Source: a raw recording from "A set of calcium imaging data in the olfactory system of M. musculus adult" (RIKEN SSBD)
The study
In vivo two-photon GCaMP imaging of the adult mouse olfactory system (sensory neuron cell bodies, their axon terminals in glomeruli, mitral/tufted cells), comparing activity during nasal airflow and during odors.

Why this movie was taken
It is one trial of a series on mechanosensory (airflow) responses, not chosen for what it shows and possibly uneventful. It films olfactory sensory neuron cell bodies in the epithelium of a living mouse under artificial sniffing (one cycle per 0.6 s, inferred), then probably an unnamed odor. Site and odor are inferred from a folder name; GCaMP variant is not recorded. Stimulus times are not recorded; odor onset near 49 s is inferred from sampled trials of the series. Both panels show the same 509 x 24 µm strip, 0.66 µm per pixel. Top: fluorescence in gray. Bottom: dF/F against the mean of 42-47 s, 3 µm blur: black no change, red +18%, yellow +48%, white +90% or more, blue -15%, cyan -30%. 282 frames, 0.106 s apart, each the mean of 3 scans, cover 30.0-59.8 s of a 60 s recording. No motion or bleaching correction; airflow may move the tissue.

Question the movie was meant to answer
Does fluorescence in the sensory neuron cell bodies change during artificial sniffing or the probable odor period, and if so where and when?

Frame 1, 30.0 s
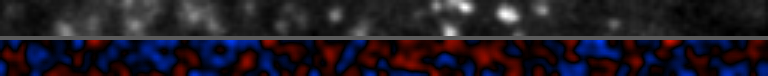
Olfactory sensory neurons are at rest or only weakly active here, as far as one frame can tell. Each neuron sends a dendrite to the nasal surface, where its cilia carry typically one type of odorant receptor, and an axon to the olfactory bulb. From other work, receptor binding raises cAMP through Golf and adenylyl cyclase 3, opening cyclic nucleotide-gated channels; calcium-activated chloride current amplifies the depolarization, and spiking lets calcium into the soma, where GCaMP reports it. Many of these neurons also respond to air pressure in isolated preparations, apparently through the same cascade, so airflow alone might drive some of them. The trial tests this under artificial sniffing, then probably with an odor that should recruit only cells with matching receptors.

About a dozen or more somata stand out, roughly cell-sized spots, with a few much brighter than their neighbours. Those bright cells may express more GCaMP, hold higher resting calcium or lie closer to focus; brightness alone does not show firing. Relative to the later reference period, small rises and falls are interspersed and do not outline individual somata, which fits noise or slight tissue movement. Rises are somewhat commoner around the brightest cells, so a weak shared difference remains possible.

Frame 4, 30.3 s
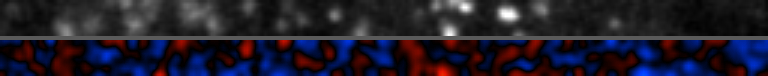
The sensory neurons show no clear calcium response over these 0.3 s, about half of one inferred sniff cycle. The same somata keep nearly the same brightness, while small rises and falls between them change sign or shape from frame to frame. Somatic calcium and GCaMP usually take several hundred milliseconds or longer to decay, so reversals within about 0.1 s fit detection noise or slight tissue shifts better than firing.

The strongest rise now lies beside a bright soma at the strip's edge, but it appears in only one frame. A cell starting to fire could look like this, as could a small displacement of a bright cell across the edge; only persistence would favour firing. The surplus of rises around the brightest cells noted earlier is not steady, which weakens the idea of a shared elevation there. Half a cycle cannot rule out weak airflow responses, or a slow buildup across many sniffs.

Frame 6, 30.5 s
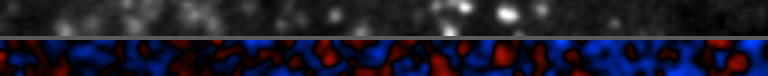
The sensory neurons still give no clear calcium response over these 0.2 s, but the strip dims together: falls outnumber rises by about two to one at 30.4 to 30.5 s and reach roughly 10% in the dim stretch, while most somata hold their brightness. A dimming this quick that ignores the somata is unlikely to be calcium leaving many cells; a slight focus shift or a change in background signal explains it better, and airflow could cause either.

The rise beside the bright soma at the strip's edge weakens but remains over three frames. The brightest soma nearby also carries a small rise, rounder and stronger by 30.5 s. Slowly decaying somatic calcium could persist like this. However, both rises lean toward the same flank of their cells, with falls near the opposite flank. Firing should brighten a whole soma, so a tissue shift of about 0.1 µm or less relative to the reference period is probably the better explanation. Bright cells would show such a shift most because their edges are steepest. Slightly raised calcium in these two neurons remains possible, but nothing yet marks a sniff-locked response.

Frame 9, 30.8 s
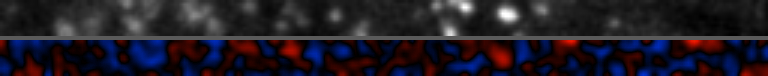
The sensory neurons still show no clear sniff-locked calcium response, although the notes now span slightly more than one inferred cycle. The shared dimming at 30.4 s is over by 30.6 s, a recovery within about 0.2 s, and weak rises and falls again balance between somata that keep their brightness. Any airflow effect on calcium must therefore be small, slow or confined to few cells.

The brightest soma is the exception: it stays slightly above its later reference level in every frame, with the rise strongest on one flank and extending lower on the cell by 30.8 s. The soma at the strip's edge loses most of its matching rise and even dips at 30.6 s, so the two cells do not behave as one rigid piece of tissue. Slightly higher resting calcium in the brightest neuron would persist like this, but that neuron sits somewhat less than 0.1 µm from its reference position, so a small local displacement or slow drift explains the lopsided rise more simply. Because the soma does not visibly brighten over this interval, this looks like a standing offset rather than the start of a firing response.

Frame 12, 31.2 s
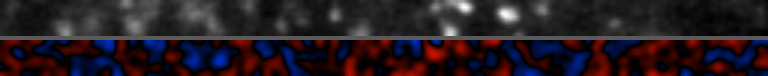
The sensory neurons still show no convincing calcium response, but the strip dims together a second time: falls dominate at 31.0 and 31.1 s, about 0.6 s or one inferred sniff cycle after the dip at 30.4 s, then rises dominate at 31.2 s. The dip is strongest at 31.1 s in a dim stretch with few visible somata, and it reverses within one frame. Calcium leaving and re-entering many cells would be slower and should follow the somata, so a brief focus shift or a change in background signal is more likely. Airflow could move the epithelium this way once per sniff, although two dips cannot establish a rhythm.

The brightest soma loses most of its rise by 31.2 s, which weakens my reading of a standing offset and of higher resting calcium. A small rise appears beside the neighbouring cluster of bright somata, partly between cells, as the whole strip rebounds. Only persistence centred on one soma would suggest that a neuron there had started firing.

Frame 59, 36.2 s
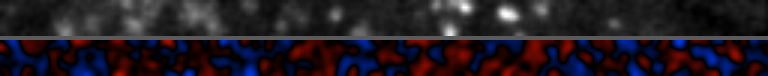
The sensory neurons show no lasting calcium change after about eight inferred sniff cycles: the same somata have about the same brightness at 36.2 s as at 31.2 s. This weakens the slow buildup I left open earlier, at least for this stretch, though small responses could still be hidden in the flicker.

That flicker is not all noise. The shared swing repeats with a period of 0.6 s for about eight cycles, averaging only about 1% either side of the mean, so the tissue is probably rocking slightly in depth with each inferred sniff. One of its largest swings shows why: at 35.4 s, rises spread between the somata, while the bright neuron's dimmer neighbour and, faintly, an isolated soma farther along dim and blur. By 35.7 s the dim stretch falls below reference as those somata sharpen again, with small rises on the brightest neuron and that neighbour. Firing should brighten somata and decay gradually, not brighten their surroundings while they fade. Airflow is the likeliest driver of this movement; breathing at the same rate could look alike.

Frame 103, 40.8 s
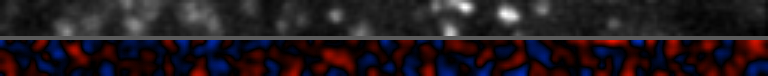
The sensory neurons show no lasting calcium change after roughly seven or eight more inferred sniff cycles. The same somata are about as bright at 40.8 s as at 36.2 s, so a slow buildup under airflow looks still less likely, although weak responses within the flicker cannot be excluded.

The shared swings keep a period near 0.6 s through this whole interval, about eight cycles, averaging about 1% either side of the mean. Near its end, falls dominate at 40.0 to 40.1 s and again at 40.5 to 40.6 s, while rises are commoner at 40.2 and 40.8 s. Both include dim stretches without distinct somata. At 40.8 s the bright neuron's dimmer neighbour also softens slightly, as at 35.4 s, again favouring tissue movement in depth over firing. So long a run at the inferred sniff period makes airflow the likely driver, although the stimulus times needed to prove it are missing.

The edge soma's cluster gains a small rise at 40.4 s, but by 40.5 s it is mainly along one flank, which fits displacement better than a decaying calcium response.

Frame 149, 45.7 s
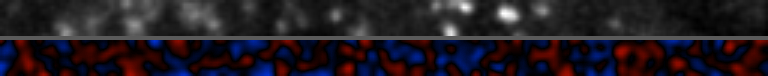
The sensory neurons still hold a steady baseline after about eight more inferred sniff cycles: the bright cluster, the brightest soma and the dimmer isolated cell all look much as they did at 40.8 s. Most of these frames fall inside the reference period, so small average deviations are built in. The stronger evidence against a slow calcium buildup is the unchanged raw brightness of the somata.

The shared swing also continues, still with a 0.6 s period and about 1% either side of the mean, so each inferred sniff probably nudges the epithelium. Its single beats are irregular: the dip at 44.8 s is deepest in dim stretches at both ends, while the bright somata barely change; most of it is gone by 45.0 s, and near 45.4 s, when a dip would be due, rises are commoner. Where resting fluorescence is low, a small background or focus change makes a large fractional swing, so this probably is not firing. The neurons therefore appear to approach the probable odor without a convincing calcium response to airflow, though weak activity could be hidden under the movement.

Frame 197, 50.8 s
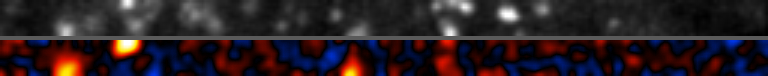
A few sensory neurons have entered a sustained calcium response, the first convincing one in this trial, and it fits the probable odor near 49 s. Three cell-sized sites begin to rise almost together at about 48.5 s and stay raised through 50.8 s, nearly four inferred sniff cycles. The strongest soma passes +50% at about 49 to 49.5 s and reaches +90%, where the display saturates, by about 50.5 s; the second climbs to about +50%, and the third to roughly +40%, with strong fluctuation and a peak on one flank, perhaps an overlapping neighbour.

The brightest somata barely change, and rises occur at both long edges of the strip without matching falls, which argues against a focus change or simple sideways shift. Such sparse activation probably reflects matching odorant receptors, with cAMP-driven firing sustaining calcium entry. The responders show no sniff-locked modulation beyond the strip's own 0.6 s swing; slow decay of calcium and GCaMP could smooth it out. A dim site beside the edge soma's cluster also rises from about 48.8 s and holds about +15%, well above its earlier flicker. The cluster hardly shifts, so this is probably a weak fourth responder.

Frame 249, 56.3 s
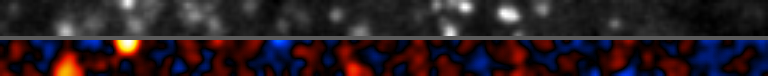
The responding sensory neurons have passed their calcium peak, and two of the three strongest still hold clearly raised calcium nearly eight seconds after onset. The strongest soma is brightest near 52 s; its raw fluorescence response then eases by about a quarter, a fall mostly hidden because the dF/F display stays close to its +90% ceiling. The second peaks at about +55% between 51 and 54 s and eases to about +40%. Both probably still receive odor, or odorant lingering in mucus, and keep firing; indicator decay alone would normally be faster. The third falls further, from about +40% to roughly +20%. Calcium feedback onto the transduction channels could cause such adaptation, but displacement of this edge cell could contribute.

The weak site beside the edge soma's cluster fades from about +15% to +5%. Its smooth decline resembles the third cell's more than a tissue shift, so it is probably a weak, adapting responder. No new responder appears. At 55.2 to 55.3 s, rises spread between somata, then the dim stretch falls by 55.5 s; such swings still recur every 0.6 s, as in the pre-odor period, so movement remains likelier than firing. The two persistent responders show no clear sniff-locked modulation.

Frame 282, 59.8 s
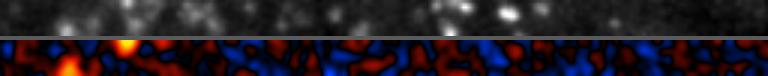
Two sensory neurons still hold raised calcium at the end of the movie, about eleven seconds after onset, so odor drive or lingering odorant probably still keeps them firing. The strongest soma has eased from near +90% to mostly about +50 to +80%, and is near the low end at 59.8 s, suggesting partial adaptation or weakening odor drive. The second also declines slowly, from about +40% to a little above +30%. The third has nearly returned to reference, as has the weak site beside the edge soma's cluster, so their responses were more transient.

Other somata show no sustained response. Rises spread through the dim stretch at 58.9 to 59.0 s and reverse by 59.2 to 59.3 s, too fast and diffuse for somatic calcium. This is one of the larger beats of the 0.6 s swing, which persists to the end, so tissue motion or background remains likelier.

Overall, this trial shows sparse, sustained activation consistent with the probable odor. Airflow probably rocks the tissue slightly, but no soma gives a convincing calcium response to it. Without stimulus times, neither the odor trigger nor weak sniff-locked activity can be settled.

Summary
Olfactory sensory neurons usually express one type of odorant receptor. From other work, receptor binding raises cAMP, opens ciliary channels and drives spiking, and the calcium that then enters the soma is reported by GCaMP.

From 30 to about 48 s, under inferred artificial sniffing, the somata held a steady baseline. A small strip-wide swing, about 1% either side of the mean, repeated every 0.6 s and continued to the end. It was spread through dim tissue, and some somata dimmed as others brightened, so airflow probably rocks the epithelium slightly in and out of focus.

Three somata then responded almost together, from about 48.5 s. Their calcium climbed over two to three seconds, was highest around 51 to 54 s and slowly declined. The strongest reached +90% or more and remained well raised, the second eased from about +55% to a little above +30%, and the third had nearly returned to reference. A weaker fourth site, about +15%, also rose and faded. Most visible somata, including the brightest, showed no sustained response. Matching receptors probably explain this sparse activation.

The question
Partly. Fluorescence rises clearly in three cell-sized sites during the probable odor period, and weakly in a fourth; two remain raised at 59.8 s. Onset near 48.5 s is slightly before the inferred 49 s, which is itself approximate. In three sister trials of the same field, the same three somata rise at 48.4 to 48.9 s, and the fourth site rises weakly too. A timed stimulus fits this best, though its record is missing.

For airflow, fluorescence does change rhythmically, but mostly not as a response of the neurons. The 0.6 s swing has nearly the same phase in all four trials, so it follows a clock tied to the recording, probably the sniffing device, rather than free breathing. No soma gives a convincing sniff-locked calcium response: somata swing by no more than about 3 to 4% either side, in opposite directions in different cells. Weak responses, or signal from processes out of focus, could hide within this; sniff-locked calcium without added odor is known in these neurons' axon terminals (PMC7378796). Because the movie starts at 30 s, and the reference is taken during probable sniffing, it cannot exclude elevation already established by airflow.

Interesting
1. The responders differ in time course: the third subsides while the others persist. This could reflect receptor affinity or adaptation. I am confident of the difference, because the sister trials repeat it, less of its cause; response shape also varies between these neurons in other work (PMC9354957). Several odor concentrations, with a wider field and motion correction, would test it.

2. Calcium in the second responder builds over two to three seconds, several inferred sniffs, without obvious steps. Odor may accumulate in mucus, or slow calcium and GCaMP kinetics may integrate spiking. I am confident of the slow rise, not its source. Recording odor concentration, sniff phase and spikes alongside calcium would separate these.

3. The brightest somata do not respond. They may lack matching receptors, or high resting calcium may leave their GCaMP little range. The lack of response is fairly clear, the cause unknown. A broad odor panel, then forskolin or high potassium, could distinguish unmatched cells from saturated or unhealthy ones.

